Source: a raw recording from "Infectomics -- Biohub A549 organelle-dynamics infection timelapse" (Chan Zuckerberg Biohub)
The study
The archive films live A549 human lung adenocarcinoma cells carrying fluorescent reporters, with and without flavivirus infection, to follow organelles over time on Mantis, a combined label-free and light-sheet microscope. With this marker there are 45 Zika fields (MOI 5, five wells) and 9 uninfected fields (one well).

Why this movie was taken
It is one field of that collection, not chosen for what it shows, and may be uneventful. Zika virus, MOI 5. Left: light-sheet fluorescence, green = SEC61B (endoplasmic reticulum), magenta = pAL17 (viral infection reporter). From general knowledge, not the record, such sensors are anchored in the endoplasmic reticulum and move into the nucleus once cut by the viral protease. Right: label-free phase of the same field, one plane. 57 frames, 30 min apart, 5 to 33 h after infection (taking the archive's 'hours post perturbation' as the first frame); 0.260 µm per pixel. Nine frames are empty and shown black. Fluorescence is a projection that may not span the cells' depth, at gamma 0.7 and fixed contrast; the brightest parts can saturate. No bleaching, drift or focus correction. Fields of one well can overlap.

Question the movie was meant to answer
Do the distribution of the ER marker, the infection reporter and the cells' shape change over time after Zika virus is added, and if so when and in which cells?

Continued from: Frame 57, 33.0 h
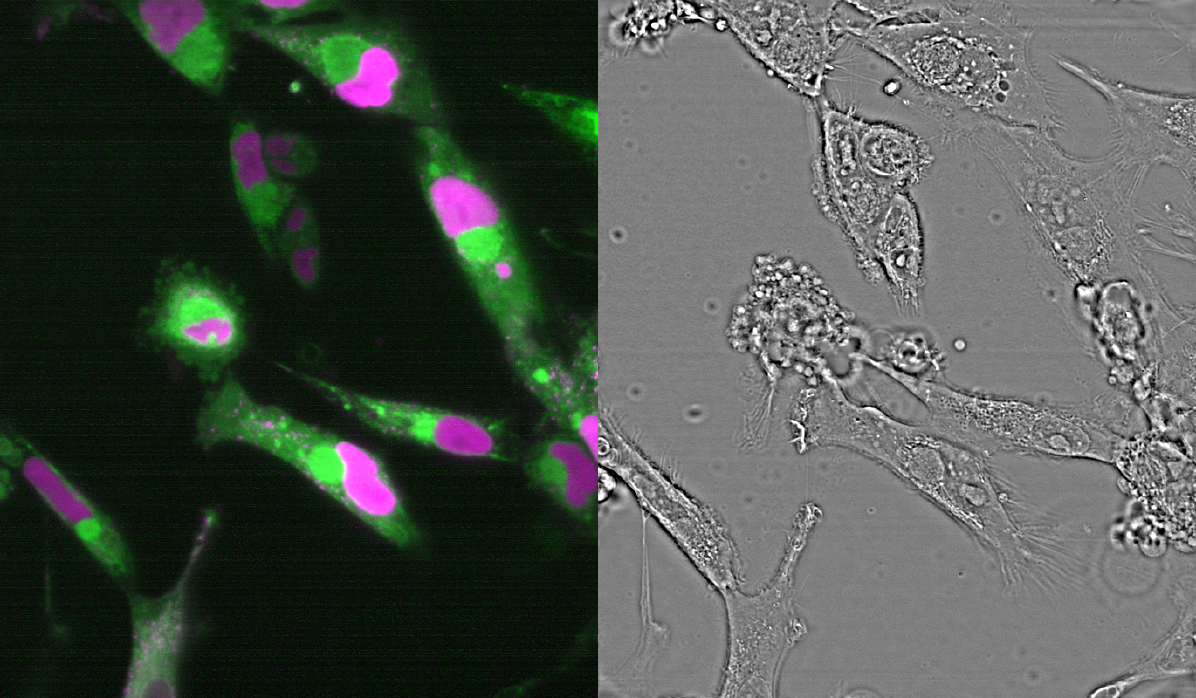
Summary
Zika virus builds and cuts its polyprotein at the ER, the network marked by SEC61B. pAL17 probably moves to the nucleus when viral protease cuts it. At 5 h most cells had a spread ER and dim nuclear pAL17. Nuclei began to outshine their cytoplasm at about 7 h in the star-shaped cell, and nearly all measurable nuclei did so by 13 h. Three cells divided (8.5–9.5, 10.5–11 and 15–15.5 h), and their daughters quickly re-imported pAL17, so the nuclear pool is soluble. Clefts opened around some nuclei from about 14.5 h and often closed again. SEC61B masses in nuclear hollows were clear in some cells from about 16 h and common by 20 h; one formed in view at 22–22.5 h. Many of these cells kept crawling. Deaths were scattered: 18.5–19.5 h, two at 23.5–24 h (one of them probable), 26 h, probably 29.5–30 h, and 31–31.5 h at the upper left edge. Another cell was blebbing and shrinking at 33 h. The star-shaped cell died without a compact mass, so mass and death are not tightly linked.

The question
Yes for the reporter and the ER, only partly for shape. In the star-shaped cell nuclear pAL17 nearly doubles from 6 to 10.5 h while its cytoplasm dims, so the nucleus goes from about 0.7 to 2.3 times its cytoplasm and to about 5 times by 16 h. Bleaching cannot explain the gain. Three uninfected fields, all from one well and two of them overlapping, keep nuclei at about 0.5–0.7 of their cytoplasm to 33 h and show no compact SEC61B masses; two other Zika wells repeat the nuclear shift between about 8 and 16 h. ER condensation and nuclear indentation follow from about 16 h, close to the 16 h onset in other Zika work (PMC10754076). These two changes are therefore very probably viral. Cell shape changes throughout. Blebbing and division also occur without virus, so single deaths cannot be assigned, but cells come to cover much more of each uninfected field while cover falls in another Zika field. At 33 h a cell at the lower edge still has a dim nucleus, puncta and no visible mass, so it is probably uninfected or late.

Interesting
1. SEC61B masses sit in nuclear hollows, often ahead of the nucleus in crawling cells. They match the viral ER compartments that form near the centrosome beside bean-shaped nuclei in Zika-infected astrocytoma cells (PMC8699624), so the two ideas, virus and centrosome, are compatible. What presses on the nucleus is still uncertain. Staining for double-stranded RNA, NS3 and a centrosome marker, with electron microscopy, would test this.

2. One large nucleus lost pAL17 at 15–16 h without dividing, stayed near its cytoplasm's level until about 22 h, then partly refilled by 24 h; the cell was lost at 29.5–30 h. A temporary envelope rupture followed by repair, or a reversible import failure, would fit, and I am fairly sure it was not mitosis. Co-expressing a nuclear import reporter and a DNA-binding envelope-rupture sensor would test it.

3. A pAL17 body stayed separate from the large right-hand nucleus from 27.5 to 33 h. It is probably a micronucleus, perhaps from nuclear deformation because no division was seen in that cell. A thin bridge remains possible, since an earlier body rejoined. Live DNA and lamin imaging in three dimensions would show whether it contains chromatin and is detached. Uninfected cells here also have lobed nuclei, so counting such bodies in both conditions is needed to test whether Zika matters.

